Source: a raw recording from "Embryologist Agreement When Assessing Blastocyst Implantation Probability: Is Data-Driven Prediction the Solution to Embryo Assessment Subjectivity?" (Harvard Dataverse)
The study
Embryologists and a model graded videos of human IVF embryos for implantation probability, and three embryologists gave Gardner scores. There are no treatment or control groups. This embryo's grade and outcome are not given in the caption.

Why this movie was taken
It is one recording of many, collected so that assessments of the same embryos could be compared; it was not chosen for a particular event and may be uneventful. It shows one living human embryo in a round microwell of a time-lapse incubator (EmbryoScope-type, inferred). Grey is label-free transmitted light at one focal plane, so out-of-focus parts may be missed; the large ring is the well wall. There are 352 frames about 20.1 min apart (slightly uneven), from 1.1 to 118.4 h on the instrument's clock (zero inferred to be insemination); frame 100 = 34.1 h, 200 = 67.5 h, 300 = 101.0 h. No stimulus or treatment is recorded; insemination method and culture conditions are unknown. Pixel size is not recorded. Made from a compressed MP4, shrunk, with corner labels blanked, one fixed contrast and no registration. Abrupt whole-field changes of position, focus or brightness are probably from the instrument or dish handling.

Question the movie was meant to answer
How does this embryo's appearance change over the recording, what visible events occur, and when?

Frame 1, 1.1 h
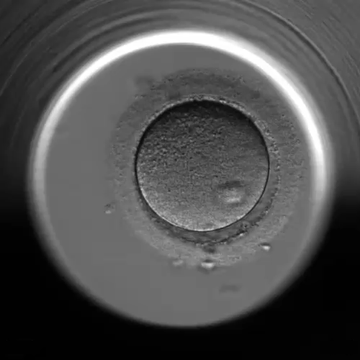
The system is a single human egg, presumably just inseminated, that must build an embryo from maternal stores. Its large cytoplasm holds the mitochondria, mRNAs and proteins that run the first divisions, before the embryo's own genome takes over, mostly around the four- to eight-cell stage in other human work. The zona pellucida, a glycoprotein coat, surrounds it and holds the later cells together. In a normal course, sperm-triggered calcium oscillations complete meiosis II, two pronuclei form and break down, cleavages follow, and the cells compact and pump fluid to make a blastocyst by about day five. The recording tests how far and how regularly this embryo follows that course.

At 1.1 h the egg is one undivided, smoothly rounded cell with no furrow and no recognisable pronuclei, as expected so soon after insemination. A perivitelline space is open mainly along one side, between the membrane and the zona. The cytoplasm is granular, as packed organelles would make it; one half looks coarser, but movie compression can cause that, so it is not evidence that organelles are sorted to one side. The smooth off-centre spot could be an out-of-focus polar body lying over the egg, a vacuole or an organelle-poor patch, so neither fertilisation nor meiotic completion can be confirmed yet. The nearly bare zona at this hour would fit ICSI, but that is a guess.

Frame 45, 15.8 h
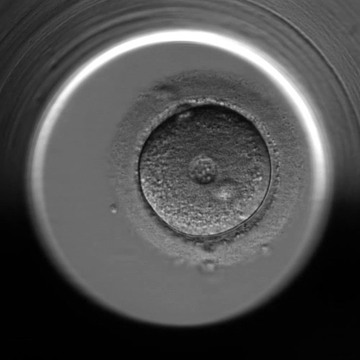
The egg has moved from meiotic exit into the pronuclear stage, which points to activation. By 3.4 h a small body lies under the zona at the egg's margin, where none was visible at 1.1 h, and it stays there. Its timing fits the second polar body, which would discard one set of maternal chromatids as calcium signalling releases the meiotic arrest, though its extrusion was not caught.

From about 7 h two faint bodies appear in the cytoplasm near the egg's centre. They enlarge and draw together, and by 9.8 h they form one round, overlapping outline, which is clear by 10.8 h and slightly larger by 15.8 h. These are probably the two pronuclei meeting: new envelopes close around decondensing chromatin, and in other human zygotes microtubules and dynein carry pronuclei inward. The internal dots are probably nucleolar precursor bodies. Once stacked, the pair looks like a single pronucleus, and the separate bodies were faint, so a count of two is likely rather than proven.

The smooth off-centre spot predates both bodies and persists beside them, so it is probably not a pronucleus; an overlying first polar body or a vacuole remains possible. The egg has not cleaved.

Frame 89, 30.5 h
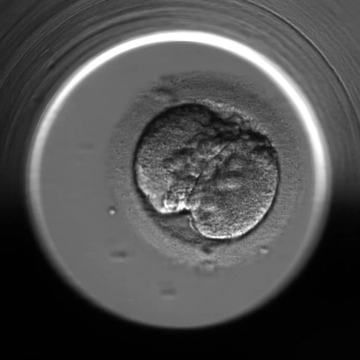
The zygote has finished its pronuclear stage and entered its first mitotic cleavage. From 18.1 h the stacked pronuclei slide or turn apart, and by about 20 h two overlapping discs are recognisable, which supports two-pronuclear fertilisation. Their nucleolar precursor bodies gather near the overlap by 23.2–25.5 h; in other human zygotes chromatin clusters at this interface, easing capture by the spindle.

Both pronuclei are still present at 27.2 h and gone at 27.5 h, so their envelopes come apart within one 20-minute gap, presumably as CDK1–cyclin B activity rises after DNA replication. The cytoplasm becomes more finely and evenly textured, probably as organelles redistribute for mitosis. The smooth spot outlasts the pronuclei, confirming it is neither of them.

The egg stays round until 29.5 h, flattens along two sides at 29.8 h, and by 30.2 h a furrow, presumably driven by an actomyosin ring, is splitting it into two roughly equal blastomeres. Irregular membrane and small blebs crowd the division plane through 30.5 h: this may be transient ruffling after cytokinesis or early fragmentation.

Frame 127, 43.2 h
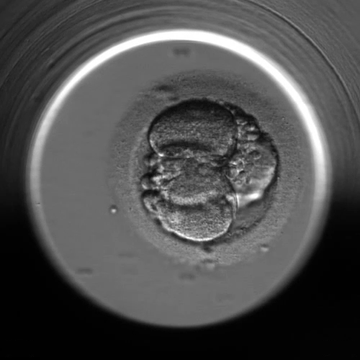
The embryo completes its first cleavage, holds at two cells for most of this interval, then divides both blastomeres in turn, about an hour apart. By 32.5 h the blastomeres have rounded into smooth, overlapping, roughly equal spheres. They change little through 41.2 h, consistent with a long interphase of DNA replication and preparation for mitosis run largely on maternal stores; no nuclei are clear in this plane.

The membrane bodies along the cleavage plane persist as rounded vesicles for over ten hours, so they are better explained as cytoplasmic fragments than as transient ruffling. Blebbing of an unstable cortex during cytokinesis probably shed them.

The left blastomere elongates at 41.5 h and is split into an upper and a lower cell by 41.9 h, while its sister stays one smooth sphere through 42.5 h. That sister turns angular at 42.9 h and has divided by 43.2 h, giving a probable four-cell embryo. The two cells therefore keep separate mitotic clocks, and a three-cell stage lasts about an hour; modest asynchrony like this is usual in human embryos. Fragments now line both sides of the upper and lower blastomeres and cover much of the paler one beside them.

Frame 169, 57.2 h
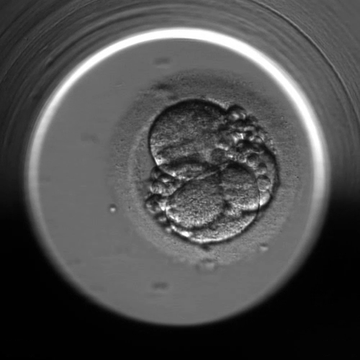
The embryo completes its second cleavage round and then pauses in a four-cell interphase. Between 43.2 and 45.5 h the blastomeres change from flattened profiles to rounder, overlapping ones, probably as the cortex relaxes after cytokinesis and the cells repack inside the zona. The pale profile keeps a smooth, cell-sized margin throughout, as expected of a blastomere partly covered by fragments. The lens-shaped areas within the lower cell are probably where it overlaps its neighbours, not extra small cells.

No new furrow is evident through 57.2 h, but the upper and lower blastomeres slowly round and shift over their neighbours, most clearly by 57.2 h. This could be early mitotic rounding or passive repacking. The cells are presumably replicating DNA as the main wave of genome activation approaches, though neither is visible here. Fragments persist in both clusters without obvious resorption, so their cytoplasm remains outside the blastomeres.

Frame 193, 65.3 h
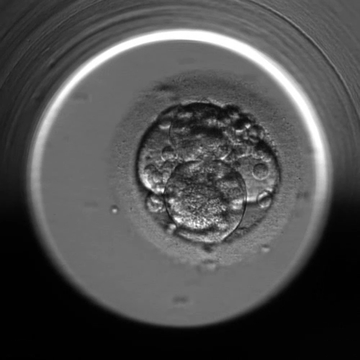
The embryo enters its third cleavage round, and at least the upper blastomere divides. That cell still forms one large profile at 58.6 h, though it has rounded and pulled away from its neighbours. By 58.9 h, one frame later, two smaller overlapping cells replace it, one bulging out on the side that had been open perivitelline space. The shape changes at 57.2 h therefore probably included preparation for division, not repacking alone.

From about 60 h the cells mainly settle and round, suggesting a return to interphase. Overlapping outlines suggest more than four cells, but a full eight, or synchronous division, cannot be confirmed. By 60.3 h a round, sharply outlined body is clear in the right-hand cell and it stays put: probably an interphase nucleus, though a vacuole or overlying fragment would look similar.

Fragments are displaced toward the top and in among the cells but remain. Cell borders stay distinct, so the E-cadherin- and actomyosin-dependent flattening of compaction, known from other work, is not yet evident.

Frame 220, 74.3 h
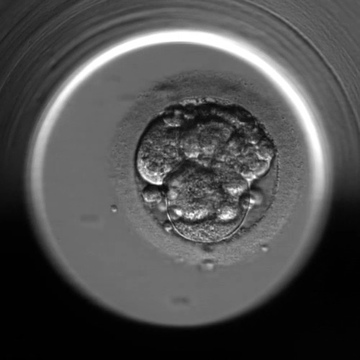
The embryo is drawing its cells together more than it is clearly adding new ones. The right-hand blastomere, spread broadly against the zona at 66.6 h, pulls inward from 68.3 h; its edges turn concave between the remaining contact points, and by 72.6 h most of it has withdrawn and rounded against its neighbours. Concave margins suggest a cortex under tension, probably from actomyosin. This could be early, local compaction, or shape change around a division; borders stay distinct elsewhere, so compaction is not established.

The presumed nucleus in this cell is last clear at 67.3–67.6 h and is gone by 68.6 h, just as the cell starts to retract. That order would fit nuclear envelope breakdown and mitotic tension, but no furrow is clear and several round bodies are present before and afterward, so a vacuole or overlying fragment remains as plausible as a nucleus.

In the lower blastomere, a dense granular region separates from a finer-grained margin by 68.3 h, either organelles withdrawing from the cortex or an overlapping cell. Fragments at the upper right become less distinct, perhaps covered or engulfed, while others persist between cells and zona.

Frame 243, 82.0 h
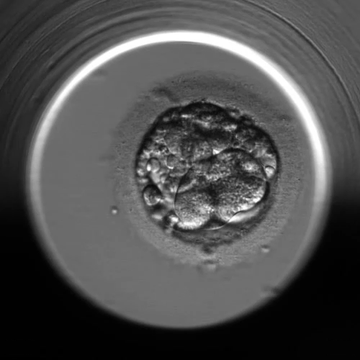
The embryo's visible surface diverges: its upper and side regions fill with many small bodies, while the lower cells stay large. The left blastomere, still one broad granular profile at 75.6 h, is crowded with vesicle-like bodies by 78.0 h, and these spread through 82.0 h. The right cell rounds sharply at 77.6–78.0 h, as a cell does on entering mitosis, then is also replaced by smaller profiles. Many look smaller than normal daughter cells. Blebbing around division, new fragmentation, and older fragments moved over the cells or into focus would all look like this, so loss of whole blastomeres is not shown.

In the lower group, a notch deepens from 77.0 h, forming two granular lobes by 82.0 h. This favours cleavage or overlapping cells over the organelle withdrawal considered earlier, but a smooth outline still spans the notch, so separation is unproven. The group then tilts and shifts up and right, and its finer-grained margin shrinks. Borders remain distinct, so the earlier inward pull did not lead to general compaction.

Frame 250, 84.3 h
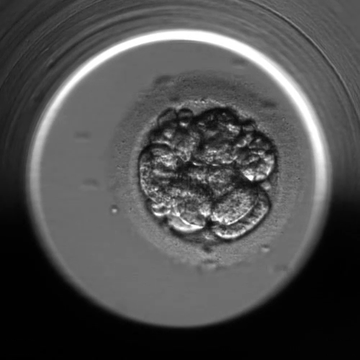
The embryo reorganises rapidly into a mass of smaller cells, probably through division of the lower group together with repacking inside the zona. The large lower profile becomes angular at 82.3 h and smaller by 82.6 h, and by 83.3 h several granular lobes occupy its place. Cleavage is therefore more likely than before, although no furrow was followed to completion and rotation of the cell mass could contribute.

On the left, broad granular cells replace the crowd of vesicle-like bodies between 82.6 and 83.3 h. Whole cells therefore remain on this side, and many of the bodies were probably transient mitotic blebs, or fragments since displaced or covered. Others persist at the upper margin and the right.

After 83.3 h change slows. The cells round and their clefts sharpen, as expected when they settle after division, and at the lower right an oval cell appears to overlap a crescent-shaped neighbour. Overlap prevents a reliable count, and the deep borders argue against compaction.

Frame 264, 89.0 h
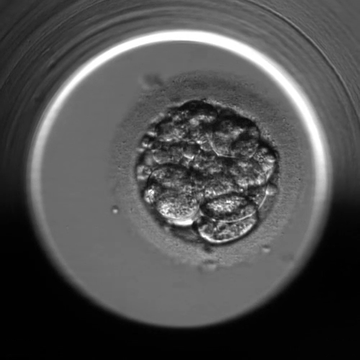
The embryo is still dividing and repacking, and its upper cells may be starting to press together. The broad left cell at 84.3 h gives way to two rounded granular profiles by 86.0 h. This fits division, although no furrow is resolved and overlap could contribute. Two large upper cells round up by 86.7 h and are parted by a deep cleft at 87.3 h; by 88.3 h they are broader and that cleft has closed. Spreading after mitosis or early E-cadherin-dependent adhesion could explain this. It is not established compaction, because many borders remain sharp at 89.0 h.

The lower-right pair keeps its two outlines but shifts until one cell overlies the other at 88.3 h, so the brief single-cell look is overlap, not fusion. A pale, granule-free profile with a smooth outer margin at the lower left is exposed as granular cells move off it, then mostly re-covered; an out-of-focus blastomere, a vacuole, a clear fragment or fluid are all possible, since a blastomere lying off the focal plane looked similarly pale at 43.2 h. Small fragments persist at the margin, and no blastocoel is recognisable.

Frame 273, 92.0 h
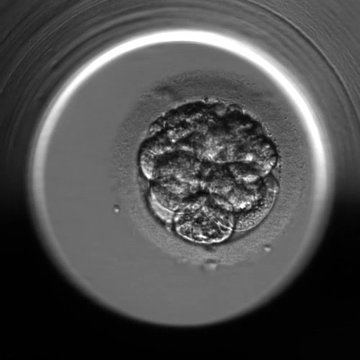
The embryo is probably starting to compact, beginning in its upper and central cells. Clefts between upper cells are still traceable at 89.0–90.0 h but blur from 90.7 h, and by 92.0 h those cells form a more continuous granular mass with a rounder margin. E-cadherin adhesion and cortical actomyosin tension would flatten contacts this way in other embryos; overlap or a slight focus change could add to the blurring.

The left margin changes from fragment-studded to a smooth, bulging cell by 90.7 h, so that cell may have spread over fragments or displaced them; others persist at the top.

Compaction is incomplete. The large lower-left cell draws inward after 90.7 h, re-exposing the pale area, whose nature is still unclear. The lowermost cell shifts left and keeps a sharp border and coarse, vesicle-like texture, while a finer-grained profile bulges out at the lower right from 91.0 h. These cells may join later or remain excluded. No blastocoel is recognisable.

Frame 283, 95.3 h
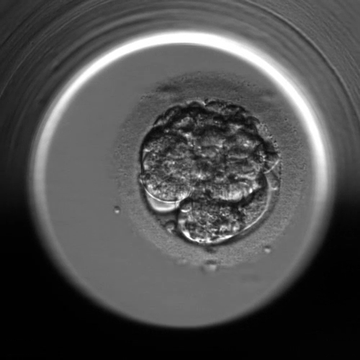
The embryo is now compacting more convincingly, but only its upper and left cells are clearly taking part. The left bulging cell and the cell below it are still parted by a notch at 93.0–93.7 h. That notch flattens from 94.3 h, and by 95.3 h they share a nearly continuous, rounded border with blurred internal boundaries. Adherens junctions and tension on the free surfaces probably widen their contacts. The right marginal cell also draws inward from 94.3 h, leaving a small pale body outside it, perhaps a fragment or part of the cell.

The lower pair stays apart. The cleft above it sharpens as the mass withdraws, while the lowermost cell broadens and its border with the finer-grained neighbour fades by 95.3 h. They may be adhering to each other, though overlap is possible; later inclusion in the morula remains open.

The pale crescent lies at the outer edge of the compacting cells, so a clear fragment or trapped fluid is likelier than a blastocoel. Small fragments beside it are also excluded.

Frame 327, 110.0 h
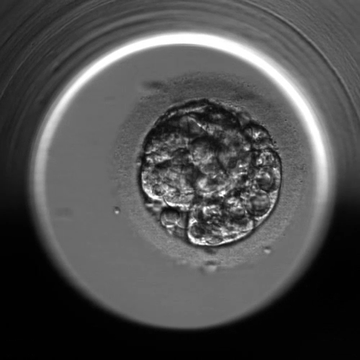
The embryo compacts its main mass, then remodels it without bringing in every cell. At 97.7 h the upper and left cells form their smoothest joint outline so far. By 100.4 h a side notch and a deep band reappear, perhaps as mitotic rounding loosens contacts, and the mass is broad and continuous again at 102.7 h; such decompaction and recompaction occurred in about 60% of human morulae in one time-lapse series [PMC9883889]. By 107.7 h it spreads into much of the space above the lower cells.

The lower-right cell changes differently: vesicle-like bodies appear at 96.0–96.3 h where it meets the main mass, fill it by 102.7 h, and by 110.0 h larger round bodies line that margin. Vacuolation or degeneration is likely, though fragmentation or small cells could look similar. A cleft still sets the lowermost cell apart, and a round body beside it stays excluded, so the morula is partial.

The pale crescent is gone by 102.7 h, which argues against a blastocoel. A rounded, smoother central area at 110.0 h could be early fluid collection or overlapping cells; no blastocoel is established.

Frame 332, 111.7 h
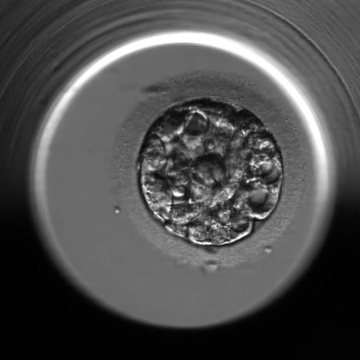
The embryo is probably beginning to cavitate: its main mass swells inside an unchanged zona, faster than cell growth alone would explain. From 110.4 h the mass spreads down the left side, flattening the excluded round body against the zona and pressing the lowermost cell into a shallower cap by 111.0 h. Smoother, clearer gaps then open among the inner cells, and by 111.4 h a round profile stands out centrally, so the smooth central area at 110.0 h may have been partly this cell rather than fluid. In other blastocysts, Na⁺/K⁺-ATPase draws in water through aquaporins while tight junctions retain it. Repacking could contribute, and no single continuous blastocoel or clear inner cell mass is recognisable yet.

The right marginal cells keep sharp clefts and contain large, smooth round bodies. These favour vacuolation, though small enclosed cells remain possible. These cells have not visibly joined the expanding mass.

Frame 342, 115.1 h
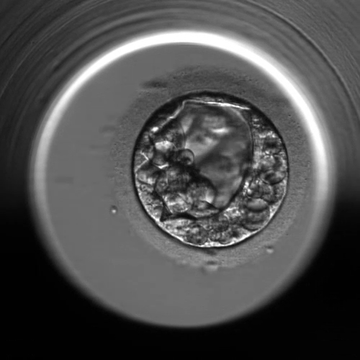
The embryo has become a cavitated blastocyst, confirming the fluid accumulation suspected at 111.7 h. By 112.1–112.4 h a clear space with a smooth right wall opens above a dense band of cells. It enlarges through 114.4 h, while a curved partition that crosses it from the start becomes hard to trace after 114.1 h. Smaller fluid pockets may have merged, or an inner cell boundary moved or flattened. By 115.1 h one large blastocoel dominates, and the whole embryo is about 8% wider than at 111.7 h and has filled its marginal notches. That requires a sealed epithelium, so the thin cavity wall is probably trophectoderm holding pumped fluid under pressure.

The round upper cell loses its distinct outline by 113.4 h, perhaps flattening into this wall. A large cell at the upper left rounds into the cavity at 114.4–114.7 h and has given way to smaller profiles by 115.1 h, as a dividing cell might, and the cavity keeps its fluid throughout. Rounded cells gather at the lower left and could include the inner cell mass, though overlapping trophectoderm or loose cells are possible.

The vacuole-like bodies on the right and the granular material below remain outside the cavity wall, pressed toward the zona. They seem excluded from the blastocyst epithelium, which extends the partial compaction seen earlier.

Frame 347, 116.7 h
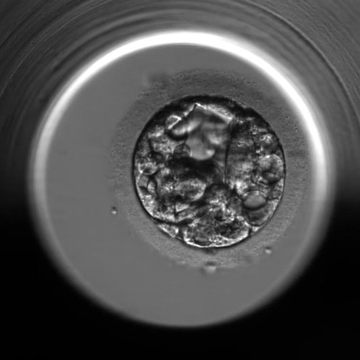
The blastocyst suddenly loses much of its blastocoel fluid and collapses. Until 116.1 h the cavity stays large and the embryo widens by about 3%. Between 116.1 and 116.4 h, within one 20-minute gap, the cavity shrinks to a small clear remnant at the top. Granular cells occupy the space on the right and below, and by 116.7 h it has not reopened. The embryo and its zona are then about 5% narrower, the coat recoiling as expected once the pressure that stretched it is gone.

Fluid loss this fast points to a leak through the trophectoderm rather than slower pumping, with tense actomyosin then drawing the walls inward. Just beforehand, a cell at the lower left rounds and bulges into the cavity, sharply by 116.1 h. In mouse blastocysts, mitotic rounding under tension can open junctions, so it could be the trigger, but neither its division nor its place in the epithelium is shown, and the cell that rounded at 114.4–114.7 h set off no collapse. Human blastocysts usually re-expand after collapse, whose mechanism is still unclear [PMC10546075]; this one must reseal first.

The vacuole-like bodies on the right persist and remain peripheral.

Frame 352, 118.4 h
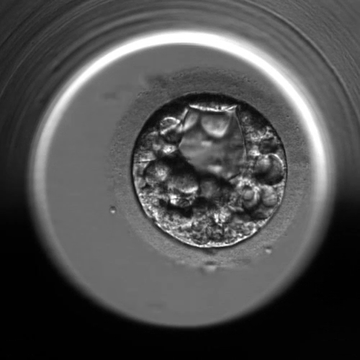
The blastocyst reseals and begins to re-expand. Its cavity stays small through 117.4 h, then enlarges from 117.7 h as the right wall moves outward, and by 118.4 h a smooth-walled blastocoel again occupies much of the upper embryo. Net fluid retention requires restored tight junctions, with ion pumping probably drawing water back in; this supports a temporary leak rather than terminal failure. The zona's inner outline widens only slightly, so most of the new space comes from cells being pushed aside.

Rounded, dark-edged cells stand out along the cavity floor at the lower left by 118.4 h. They could include the inner cell mass, but do not form a clearly compact group. Below, the notches flatten and small round bodies appear by 117.7 h, fitting fragments or degenerating excluded cells pressed against the zona. On the right, vacuole-like bodies persist outside the cavity, and the lower one gives way to two profiles by 118.1 h, through splitting or repacking.

The recording ends with a re-expanding, unhatched blastocyst that has not incorporated all its cells; implantation potential remains unknown.

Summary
A human embryo starts on maternal stores, divides without growing, then uses adhesion, tight junctions and ion pumping to build a fluid-filled epithelium. Here a probable second polar body appeared by 3.4 h. Two faint bodies, probably the pronuclei, appeared near 7 h, met by 9.8 h, and were recognisable as an overlapping pair by about 20 h; both vanished between 27.2 and 27.5 h. The first cleavage, seen at 30.2 h, left fragments along the division plane. The two blastomeres then divided in turn, by 41.9 and 43.2 h, giving a probable four-cell stage that lasted to 58.6 h. At least one blastomere divided by 58.9 h, and further divisions and repacking followed, notably at 82–86 h. Compaction probably began near 91–92 h and was clearer by 95.3 h, but lower and right-hand cells stayed apart. The main mass swelled from 110.4 h, a cavity opened by 112.1–112.4 h and one large blastocoel dominated by 115.1 h. It collapsed between 116.1 and 116.4 h, then re-expanded from 117.7 h. At 118.4 h the blastocyst remained unhatched.

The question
The movie answers the question partly. It clearly shows one smooth egg (1.1 h) becoming two cells (30.5 h), a fragmented, probably four-cell embryo (57.2 h), a crowded multicellular mass (84.3 h), a partial morula (110.0 h) and a cavitated blastocyst (115.1 h, 118.4 h). Pronuclear loss (27.2–27.5 h), the hour-long asynchrony of the second cleavage round, the collapse (116.1–116.4 h) and re-expansion (117.7–118.4 h) are also well timed. Less certain are polar-body extrusion, the first meeting of the pronuclei, cell counts and synchrony after four cells, and the exact onset of compaction, because cells overlap in one focal plane. The inner cell mass is not clearly identified. No outcome is given, so the movie cannot tell us implantation potential.

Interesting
1. A cell rounded and bulged into the cavity just before the blastocoel collapsed. Mitotic rounding might have opened a junction under pressure. The sequence is clear but causation weak, because another cell rounded into the cavity at 114.4–114.7 h without collapse, when the embryo was less stretched. Fast imaging of membrane and chromatin in donated embryos, with tracer entry, would test it.

2. Compaction left out some cells, and vacuole-like bodies persisted on the right through 118.4 h. Exclusion could remove abnormal or poorly adhesive cells, or simply reflect degeneration; in another study, cells excluded from human blastocysts had lost many chromosomes [PMC5575028]. Partial compaction is fairly certain, its cause here unknown. Sequencing excluded and incorporated cells separately, with E-cadherin and cell-death staining, would separate these.

3. Fragments appeared with the first cleavage and stayed for many hours, yet a blastocyst formed. An unstable cortex may have shed cytoplasm, and perhaps chromosomes, while sparing enough for development. Their origin at this division is likely, their contents unknown, and later loss from view may be covering or uptake. Live chromatin and membrane labelling through the first cleavage, then fragment sequencing, would test this.

